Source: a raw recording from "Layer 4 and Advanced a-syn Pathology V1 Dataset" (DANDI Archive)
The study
Alpha-synuclein preformed fibrils, which seed Lewy-like aggregates, were injected into mouse primary visual cortex (V1), and neuronal calcium was imaged there in vivo: in layer 4 at 3-6 months (Scnn1a-Cre:GCaMP8s mice) and at a late stage, 11-13 months (Thy1-jRGECO1a mice).

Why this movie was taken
It is one of many runs collected to follow V1 activity late after injection. It shows live Thy1-jRGECO1a mouse 1235 at 12 months; whether it received fibrils or was a control is not stated. The run is labelled DG, read as drifting gratings; stimulus times are not stored. Two-photon imaging of jRGECO1a, a red calcium indicator in excitatory neurons that brightens when they fire; it does not label aggregates. Left: fluorescence, fixed contrast. Right: dF/F of the same field against each pixel's 30th percentile in this clip, black 0% to white +32%; fine speckle is noise, embossed edges are tissue motion. Excerpt of raw frames 831-1430 of 1500, taken at 10 Hz, 4 averaged per frame (0.4 s), 0-59.6 s of clip time; smoothed in time and space, rigidly aligned (largest shift 0 px), bleaching not corrected. Scale not recorded; the picture may be rotated or mirrored.

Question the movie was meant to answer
Which cells or regions, if any, change in calcium signal during this visual stimulation run, when, and are any changes shared across the field?

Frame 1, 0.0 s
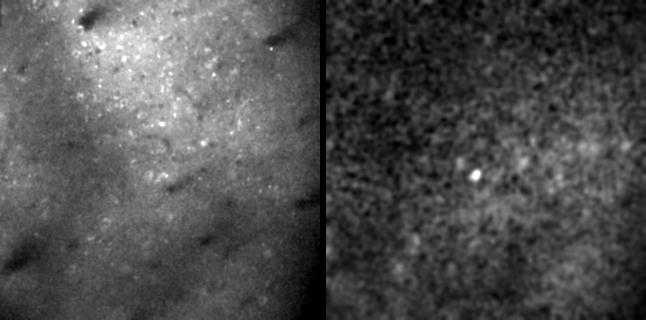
The system is the excitatory network of mouse V1, viewed in a living animal a year after injection. Pyramidal neurons carry jRGECO1a in their cell bodies and in the dendrites and axons that form the neuropil between them. When a neuron fires, voltage-gated channels admit calcium and the indicator brightens within tens of milliseconds; after firing stops it falls by half in about 0.11-0.18 s in V1 of Thy1-jRGECO1a mice [PMC6181368], so a signal lasting longer than one 0.4 s frame implies continued firing. Drifting gratings normally recruit sparse subsets of cells tuned to orientation and direction, while locomotion and arousal can modulate many cells together. Seeded alpha-synuclein could disturb that balance, but this animal's treatment is unknown and aggregates are unlabelled.

The network does not start at rest: signal is above baseline almost everywhere, by about 8% on average and by up to 14% in the dimmer quarter beyond the active cell, which suggests shared neuropil activity, although uncorrected bleaching could lift early values. One compact, soma-sized source saturates the +32% scale in a small cluster of bright cells beside a dark, probably vascular, streak, so one neuron is probably mid-transient. Many bright specks show no matching dF/F: they hold much indicator without current activity, and some may be lysosomal jRGECO1a, which accumulates in V1 neurons and responds poorly [PMC4846379]. Dark streaks are probably blood vessels, which absorb light and lack indicator.

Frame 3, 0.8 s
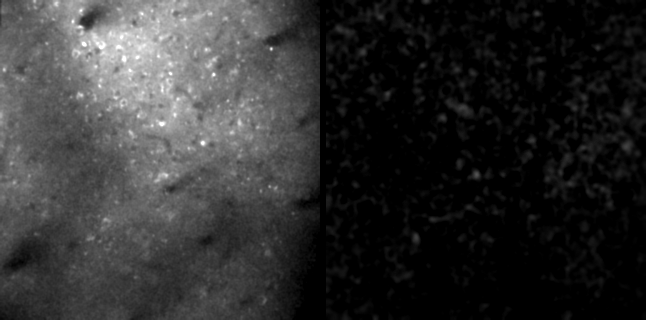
The one clearly active neuron finishes its transient. Its cell body stands about 36% above its surroundings at 0.0 s, 24% at 0.4 s and 12% at 0.8 s. That step-by-step fall fits firing that has stopped or slowed, with calcium being pumped out and buffered while jRGECO1a releases what it had bound; frame averaging stretches the decay, so the moment firing ended cannot be fixed.

The rest of the field falls with it, from about 8% above baseline to baseline by 0.8 s, and most steeply where the shared signal had been highest. Vessel-like streaks are about two thirds as bright as their surroundings and lose about two thirds as much signal. Lost background light should instead dim vessels and labelled tissue by equal amounts, so a shared decline in neuropil calcium, perhaps after a stimulus or an arousal episode, fits better. A change in laser power would not favour one region. A small focus shift cannot be excluded. No new neuron clearly switches on.

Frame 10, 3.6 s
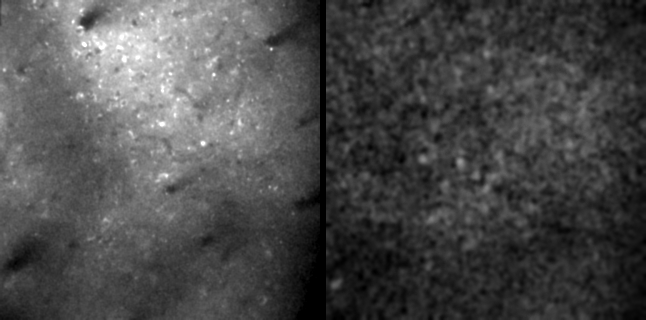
The cortex moves from a shared low to a shared rise, with a few neurons standing out above it. Signal is lowest at 1.2-2.0 s, about 2% below baseline, then climbs from 2.4 s to about 7% above it by 3.6 s. A climb lasting over a second fits neuropil calcium building as many axons and dendrites become active, perhaps from a grating or arousal. By 3.6 s the rise is stronger in a broad central band than in the dimmer tissue beyond it. Added screen light should instead give dim tissue the larger fractional gain, though slow focus or blood-volume changes remain possible.

Individual sources do not peak together. One small spot, distinct from 2.4 s before it blends into the rise, lies exactly where the first neuron was active at 0.0 s, so that cell has probably fired again, about a third as strongly. A soma-sized neighbour emerges at 3.2 s and strengthens by 3.6 s, probably a second cell with its own spike train.

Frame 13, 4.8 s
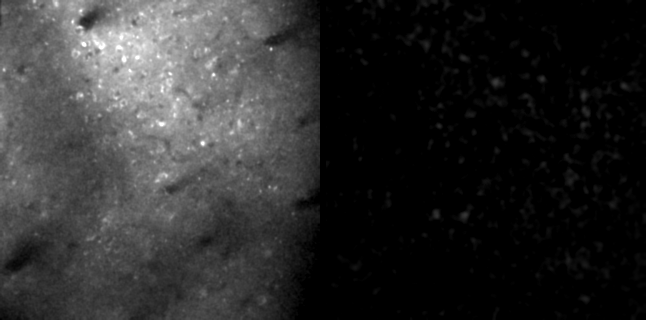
V1 neuropil on one flank of the field becomes more active, then an abrupt field-wide fall hides most of that signal. The shared rise peaks near 4.0 s, strongest in a broad patch that is still raised at 4.4 s as the rest weakens. Such regional calcium could come from axons and dendrites sharing retinotopic or arousal-related input. Within it, a few soma-sized sources brighten weakly, while the neuron that strengthened at 3.6 s fades; a separate close pair, clear by 4.4 s, remains faintly visible at 4.8 s and probably reports real firing.

The fall is fast but not too fast for neurons: the field goes from about 6% above baseline to 1% below it in 0.4 s, and jRGECO1a in Thy1 mice can halve in under 0.2 s once firing stops [PMC6181368]. Dim and bright tissue lose nearly the same fraction, about 7%, and vessels lose less in absolute terms than their surroundings, which fits falling neuropil activity better than lost background light. It comes about 4 s after the first drop, which hints at stimulus timing, but two events cannot establish a cycle.

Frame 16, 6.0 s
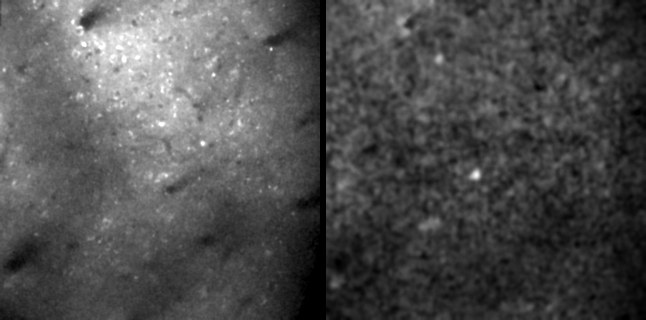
V1 passes through its deepest shared low so far and recovers within about 0.8 s, with two or three local sources standing out. Nearly the whole field is below baseline at 5.2 s, by about 6% on average. By 5.6 s the rise has begun mainly on the flank opposite the one that faded last at 4.8 s, and by 6.0 s it covers almost all tissue. One flank thus leads both the fall and the recovery, which fits activity sweeping across neuropil or a tilted tissue movement, not a uniform light change.

The clearest neuronal event is the first neuron of the clip, in the bright cluster beside the vessel-like streak: barely visible at 5.6 s, it strengthens sharply by 6.0 s, so this same cell has probably fired another burst about 6 s after the one that was ending at 0.0 s. A second compact source already leads at 5.6 s and grows more modestly. A weaker, elongated patch may be a neighbouring pair or a process. Their excess over nearby tissue suggests local calcium entry beyond the shared change.

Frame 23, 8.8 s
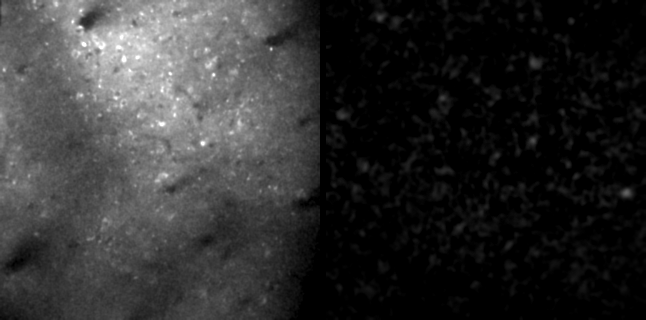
A short burst of activity in a few V1 neurons ends, then the whole field drops again. The first neuron, in the bright cluster, peaks near 6.4 s, is weaker by 6.8 s and almost gone by 7.2 s, as expected when firing slows and calcium is cleared. Two faint neighbours are clearest around 6.4-6.8 s. In the elongated patch, one compact source stands out at 6.4 s, and others nearby appear as it fades, so that patch is probably several separately timed cells. Different weak sources emerge by 8.0-8.4 s, including one near the edge of the field.

The shared signal ebbs from 6.8 s, recovers slightly by 8.4 s, then falls from about 5% above baseline to baseline within 0.4 s. This is the third abrupt fall about 4 s apart (0.8, 4.8, 8.8 s), which hints that neuropil follows a regular stimulus, though no stimulus times are stored. Vessels again lose less than the tissue around them, so lost screen light is an unlikely cause. The edge source survives the fall, so that neuron's calcium outlasts the drop in its surroundings.

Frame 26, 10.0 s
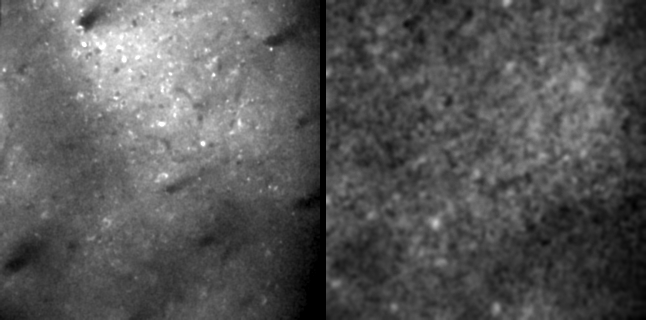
V1 passes through another shared low and rebounds strongly within about 0.8 s. Almost all tissue lies below baseline at 9.2 s, where only a few faint soma-sized sources persist; the edge neuron has nearly faded, so its calcium signal outlasted the first drop only briefly. The field then climbs from about 4% below baseline to 11% above it by 10.0 s, clearest across one flank.

The rise is close to proportional to resting fluorescence, and vessels gain about two thirds as much as the tissue around them, as expected when indicator-bearing neuropil brightens and not when light is added evenly. Shared visual or arousal input to neuropil therefore fits best. Vessel outlines do not sharpen measurably, so a focus change has little support here.

One source in a cell cluster on the opposite side is visible at 9.6 s and stands out more at 10.0 s; it is the compact cell of the elongated patch active at 6.4 s, so it has probably fired again. The other compact source, at 9.6 s, is the first neuron, weakly active for a fourth time: it sits at its usual place and the tissue has not moved sideways.

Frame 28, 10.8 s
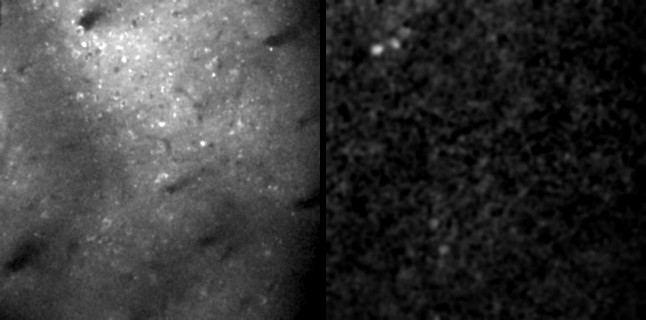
A small group of V1 neurons switches on while the signal shared by the rest of the field subsides. Near the bright cells beside a vessel-like streak, one soma-sized source appears by 10.4 s with a fainter neighbour. Both strengthen by 10.8 s, to about 22% and 17% above their surroundings, and a third, dimmer source lies alongside. They rise while surrounding tissue falls, and no dark edge accompanies them, so they probably report real firing and calcium entry. Their near-synchrony may reflect common input or similar tuning, though calcium spreading between overlapping processes could contribute.

The neuron that stood out at 10.0 s fades, as expected when firing slows, while a weak neighbour in its cluster stays just visible. The shared signal eases from about 11% above baseline to 7% at 10.4 s and 3% at 10.8 s, with most tissue still slightly raised. This graded decline lacks the abrupt drop below baseline seen earlier, and it begins only about 2 s after the fall at 8.8 s, so neuropil input does not follow a strict 4 s cycle.

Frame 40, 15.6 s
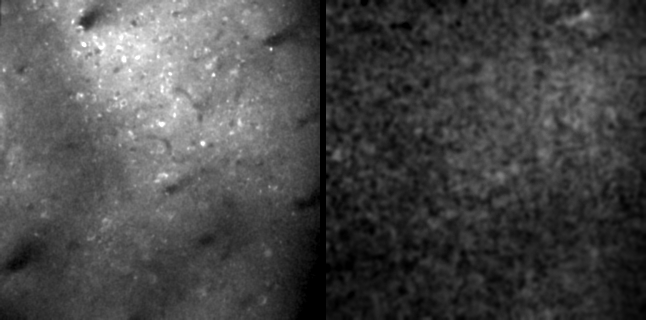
The lower cell cluster in V1 fires in turns while the shared signal passes through two shallow lows and rebounds. The three neurons active at 10.8 s are silent by 11.6 s, and shared signal stays near baseline through 12.8 s. One cell in the cluster is faintly active at 12.4 s. By 13.2 s a neighbour is brightening; it is clear at 13.6-14.0 s and gone by 14.8 s, when another cell, already weakly lit at 14.0 s, takes over. That cell was also active at 6.4 and 10.0 s, so it fires repeatedly. This staggering points to separate spike trains. A cell beside a vessel-like streak is strongest near 14.4 s, about 26% above its surroundings, and dimmer at 14.8 s, consistent with calcium clearance.

Shared signal rises by 13.2 s, peaks near 13.6 s at about 7%, falls to about 2% by 14.8 s and rebounds to 7% by 15.6 s, mainly across one flank. Neither low reaches the depth of those at 5.2 or 9.2 s, so neuropil drive varies in strength from cycle to cycle. A new elongated signal near dark edges at 15.6 s may be motion.

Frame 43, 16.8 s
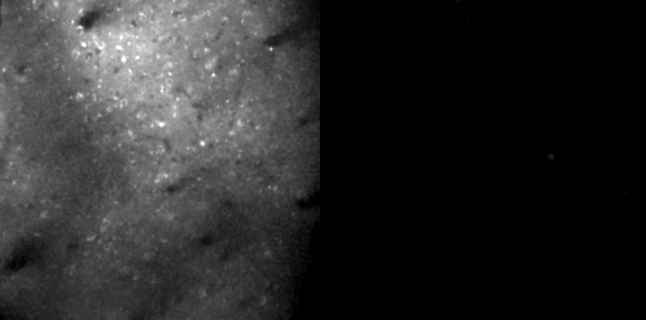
A touching pair of V1 neurons fires while the shared signal around it collapses. The source appears by 16.0 s as a short, elongated patch in moderately labelled tissue. Its two ends keep different time: one is brightest at 16.0-16.4 s, while the other peaks at 16.4 s, about 15% above its surroundings, and is still a compact, soma-sized spot at 16.8 s, when almost everything else is below baseline. That staggering favours two neighbours over a soma with a process, and the persistence, without a paired dark edge, points to local calcium entry.

The shared rise peaks at 16.0 s, mainly across one flank, then fades first on the opposite side and is gone everywhere by 16.8 s, about 6% below baseline. The fall is steep, about 15% in 0.8 s, yet slow enough for jRGECO1a to follow. Dim and bright tissue lose similar fractions, and the thin vessels keep their contrast, so slowing neuropil activity explains it better than lost background light or blur. The elongated signal near dark edges weakens by 16.0 s and disappears, so motion remains plausible there.

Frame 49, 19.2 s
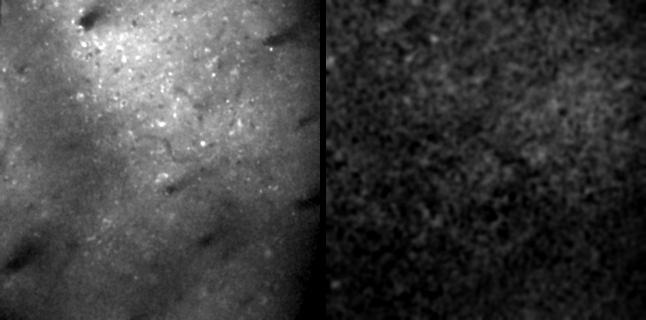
The first neuron of the clip, in the bright cluster beside the vessel-like streak, fires again while V1's shared signal is still low. The pair active at 16.8 s has faded by 17.2 s, when nearly the whole field lies about 7% below baseline, deeper than any earlier low. The first neuron reappears at 17.6 s, is strongest at 18.0-18.4 s, about 20% above its surroundings, and falls close to them by 18.8 s, probably a brief burst followed by calcium clearance. It was also active near 0.0, 6.4 and, weakly, 9.6 s, so it bursts repeatedly at irregular intervals, here without a matching rise in its neuropil. Two weaker sources near the brightest labelled region stand out at 18.4 s, so other cells are active on separate schedules.

The shared recovery comes in two stages. One side brightens weakly by 18.0 s and ebbs at 18.4 s; the opposite flank then leads a broader rise that covers most tissue by 19.2 s. Such regional order could reflect neuropil input or a tilt of the tissue, but not a uniform light change.

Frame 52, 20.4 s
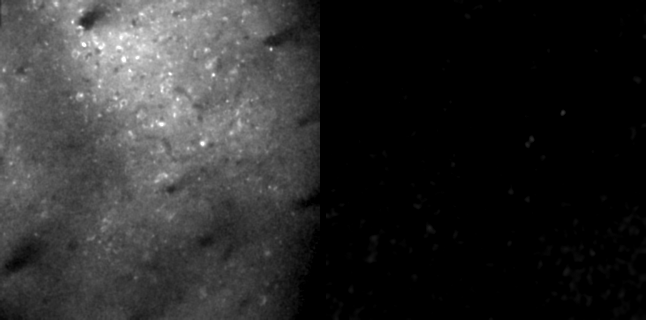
A few V1 neurons fire briefly before another field-wide collapse. One soma-sized source in moderately labelled tissue, only hinted at in the previous frame, is clear by 19.6 s, dimmer but distinct at 20.0 s and almost gone by 20.4 s. That rise and graded fall suggest a short burst followed by calcium clearance. It lies at one end of the patch active at 16.0 s, so that cell has probably fired again without its partner. Near the lower cluster, one source is visible at 19.6 s; a neighbour joins it by 20.0 s and faintly outlasts it, again probably separate spike trains.

The shared signal falls first in the brightly labelled half, and dim tissue keeps a trace longest, so a uniform loss of added light fits poorly and a regional change in neuropil input fits better.

Not every source persisting at 20.4 s need be neuronal: one tiny spot occupies a place that was below its surroundings at 19.2 s, and a close pair adjoins a very bright punctum. Sideways displacement is only a fraction of a cell body and should change the site beside the punctum by about 1%, against 9% seen, so real firing is likely there, though a shift in depth cannot be excluded.

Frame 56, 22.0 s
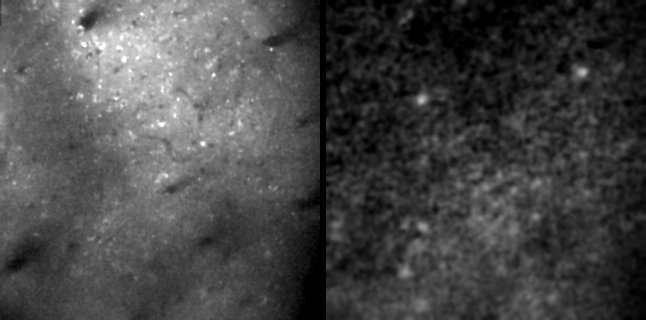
Two well-separated V1 neurons begin firing as the field climbs out of another deep shared low. Almost all tissue lies about 6% below baseline at 20.8-21.2 s. A soma-sized source at the edge of the brightly labelled region is barely detectable at 21.2 s, distinct by 21.6 s and strong by 22.0 s. The second, in moderately labelled tissue across the field, is only faint at 21.6 s and then brightens sharply. Their staggered onsets suggest separate spike trains, possibly with some shared drive, although a dark patch beside the second leaves room for slight motion. Weaker sources appear in the lower, dimmer half, one by 21.6 s and a neighbour by 22.0 s.

The shared rise starts in that dimmer half, which also held its trace longest at 20.4 s: by 22.0 s it is 10-12% above baseline, against 3-5% in the brightly labelled half. Regional neuropil input explains this well, for instance axons and dendrites sharing retinotopic drive. The winding vessel shows no gain in contrast with the rise, so a focus change has little support, though a tilt remains possible.

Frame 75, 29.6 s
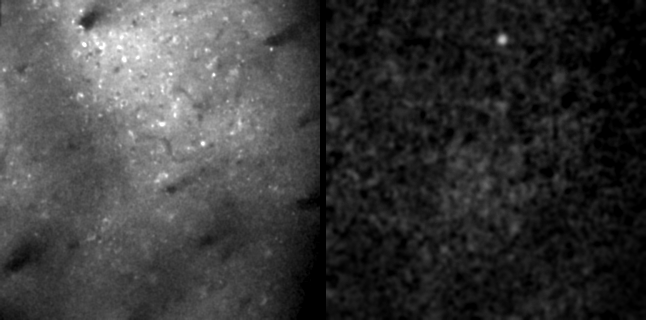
V1's dim half reaches a strong shared peak in which many neurons fire together, and then single cells resume their own schedules. At 22.4 s shared signal there is 14-17% above baseline, and by 22.8 s at least seven scattered soma-sized sources stand out, several by 20% or more. Measured sideways shifts should change these sites by under 1%, so widespread firing under shared drive is likely.

The neuron at the edge of the brightly labelled region stays distinct to 24.4 s, through a shallow dip, suggesting sustained or repeated firing. Its distant partner is gone by 23.2 s. A close neighbour of that partner is active at 24.4 s, barely visible at 27.2 s when shared signal is back near baseline, and strong at 28.0-28.4 s, so it probably fires at least twice. A compact source in the brightly labelled half, active at 25.6-26.4 s, fires again at 29.2-29.6 s without a dark edge.

The dim half holds the last shared signal at 23.2 s, the brightly labelled half carries the rise at 25.6 s, and one flank leads at 28.4 s. This changing order fits shifting neuropil input or variable tilt; fine dark-and-bright texture at 25.6 s suggests slight motion.

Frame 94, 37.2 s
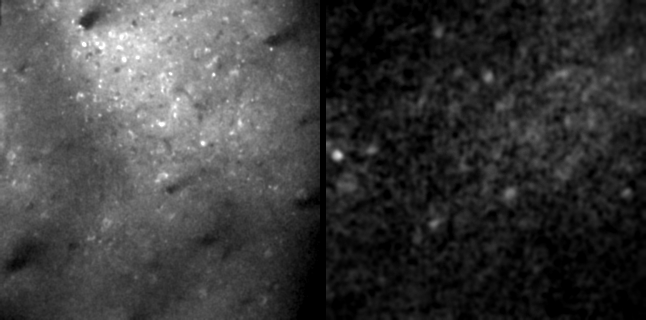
Two V1 neurons fire repeatedly on different schedules, and by 37.2 s activity is spread over several scattered cells. The compact source from 29.6 s disappears in the field-wide low at 30.8 s, returns in the same place by 33.6 s, is strongest near 34.0 s, still clear at 34.8 s and gone by 36.0 s; with its bout at 26.0 s, that makes three. Another neuron, at the far edge of the field, is active at 32.0-34.0 s, inconspicuous at 34.8-36.0 s, then strong at 37.2 s, when its cell body also looks brighter in the fluorescence. Recurrence at fixed positions supports separate bouts of firing, possibly tied to preferred gratings. A third cell flares briefly at 36.4 s on the opposite flank.

The shared signal partly recovers by 33.6 s, eases, peaks mainly on that opposite flank at 36.0-36.4 s, dips at 36.8 s and is climbing again by 37.2 s. Regional neuropil input could contribute, but the winding vessel is blurred at 37.2 s and an arc-like texture crosses that flank, so tissue has probably shifted in focus. Some weaker new spots may therefore be displaced structures; one near the flank's edge persists from 36.0 s.

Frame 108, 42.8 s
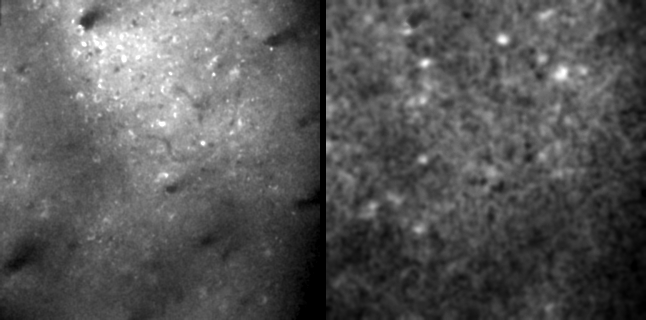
V1 neurons fire in relay, then several become active together as the field climbs out of a near-total low. The far-edge neuron fades by 38.0 s and is silent by 39.2 s, while a cell beside a vessel-like streak, already weakly active, peaks at 37.6-38.0 s and is gone by 39.2 s; it is the cell that fired near 14.4 s. A third cell, weak at 37.2-37.6 s and barely visible at 38.0 s, flares at 39.2 s, so it probably fires twice.

Shared signal rises over the brightly labelled half at 39.2 s and is lost almost everywhere by 40.8 s, about 6% below baseline. One flank leads the recovery at 42.0 s. By 42.8 s the rise is broad, about 11%, weakest in dim tissue, and at least six compact sources stand out, among them the repeating cell of 29.6 and 34.0 s. Three were already faint at 42.0 s, favouring real calcium entry, perhaps from shared visual or arousal input. Sideways shifts predict changes below 1% at the clearest sites, so this co-activity is probably real, although dark patches beside some weaker sources leave room for a small shift in depth.

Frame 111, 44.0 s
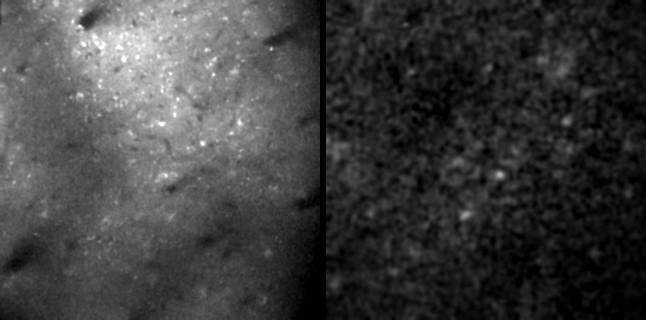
V1's synchrony breaks up as one group of sources goes quiet and a few others take over while the shared signal declines. The strongest sources from 42.8 s are still clear at 43.2 s. By 43.6 s one has vanished, another is nearly gone and a third has become weak and diffuse, while a fourth outlasts them and fades by 44.0 s. All fit firing that stops at slightly different moments; even the quickest loss is within reach of jRGECO1a, which can halve in under 0.2 s [PMC6181368], so it needs no movement out of focus.

Meanwhile, a source in the bright cluster beside the vessel-like streak, close to the first neuron but distinct from it, becomes compact and bright, and another emerges in dimmer tissue. They probably report firing, although dark patches earlier adjoined the first.

Shared signal spreads into the dim half at 43.2 s, when it is about 11% above baseline across the field, then eases to about 8% at 43.6 s and 4% at 44.0 s, falling furthest in the brightly labelled half. Tissue stays above baseline, so this is a graded decline, as expected if neuropil input wanes, and not an abrupt collapse.

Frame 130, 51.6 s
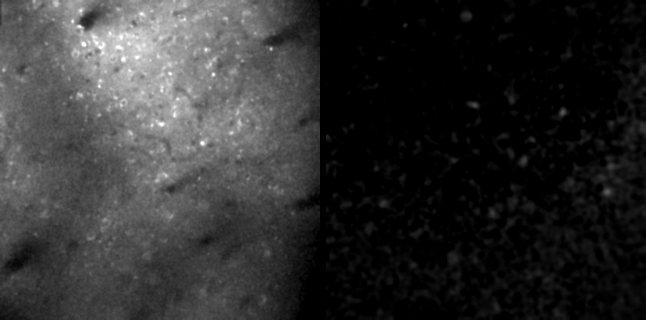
Neighbouring V1 neurons take turns firing while the shared signal passes through three lows. Both neurons that took over at 44.0 s are silent by 45.2 s, whereas a weaker cell on one flank outlasts them, within the only patch still above baseline. Close to it, one compact source is active at 46.4 s, an adjacent one at 48.0 s, and the first weakly again by 50.4 s, so these are probably separate cells, one firing twice. Another near neighbour is active at 48.0 s and again at 51.6 s. The far-edge neuron of 37.2 s is weakly active again at 46.8 s, together with a cell in the brightest labelled tissue. The repeating neuron of 29.6, 34.0 and 42.8 s fires once more at 50.4-50.8 s and is gone by 51.6 s.

Shared signal recovers slightly by 46.8-48.0 s, nearly vanishes at 48.8-49.2 s, rebounds broadly by 50.0-50.4 s, then survives mainly on the dimmer side. These shifting regions fit changing neuropil input or tissue tilt better than uniform added light. The winding vessel remains visible through the lows, so focus alone is a poor explanation, while uncorrected bleaching may deepen these late lows.

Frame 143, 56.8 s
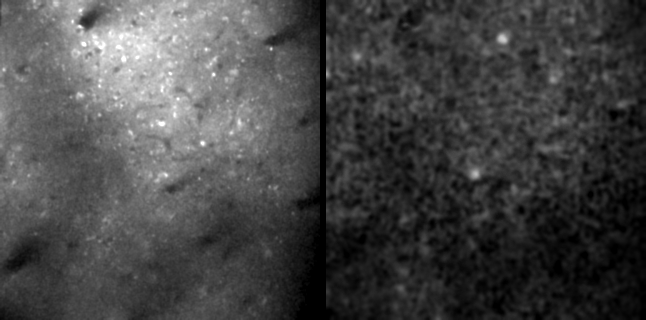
A small group of V1 neurons fires together, another collapse follows, and two familiar neurons flare on the next rise. At 52.4 s several compact sources stand out in the brightly labelled tissue. One was already weak at 51.6 s and leaves a trace at 53.2 s, when almost everything else is below baseline, so it is probably a firing cell. The strongest sits beside the brightest punctum, rises and falls over 52.0-52.8 s to 23% above its surroundings, and exceeds what the small sideways shift could produce, so it is probably a cell too.

Shared signal returns on one flank by 54.4 s and spreads over most tissue during the next 2.4 s, more slowly than many earlier rebounds. That pace fits building neuropil activity; dark edges around a large vessel mark a tissue shift that probably adds little to it. The far-edge neuron fires weakly at 54.8-55.6 s. The strong recovery also means bleaching cannot be the main cause of the recent lows.

By 56.8 s two widely separated sources, inconspicuous at 56.0 s, are strongly active: the first neuron of the clip and the repeating neuron last seen at 50.8 s. A weaker third was already faint.

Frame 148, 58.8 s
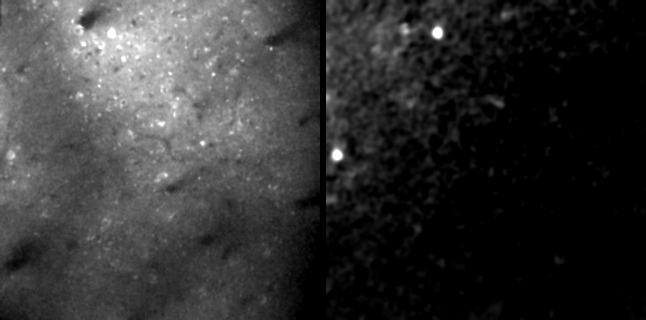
Two widely separated V1 neurons fire strongly and almost together while the shared signal retreats across the field. One lies in the brightly labelled region and is only hinted at by 57.6 s; the other, the far-edge neuron, appears by 58.0 s. Both saturate the dF/F scale through 58.8 s and their cell bodies brighten in the fluorescence, so sustained or repeated spiking is probably loading them with calcium. A third source, near the first, joins at 58.0-58.8 s and peaks at 58.4 s. The two strong cells were also weakly active together near 37.2, 46.8 and 55 s, which makes common drive or shared tuning more likely than coincidence, although the edge neuron also fired without its partner at 32-34 s.

The pair active at 56.8 s weakens and is nearly gone by 57.6 s, consistent with calcium clearance, as another small source peaks briefly.

The shared signal falls first on the flank opposite the edge neuron and spreads diagonally over about 0.8 s, leaving that neuron's side faintly raised. This gradient fits regional neuropil decline or tissue tilt better than uniform light loss. An elongated signal emerges beside a vessel, where movement could contribute; weaker spots beside dark patches are equally insecure.

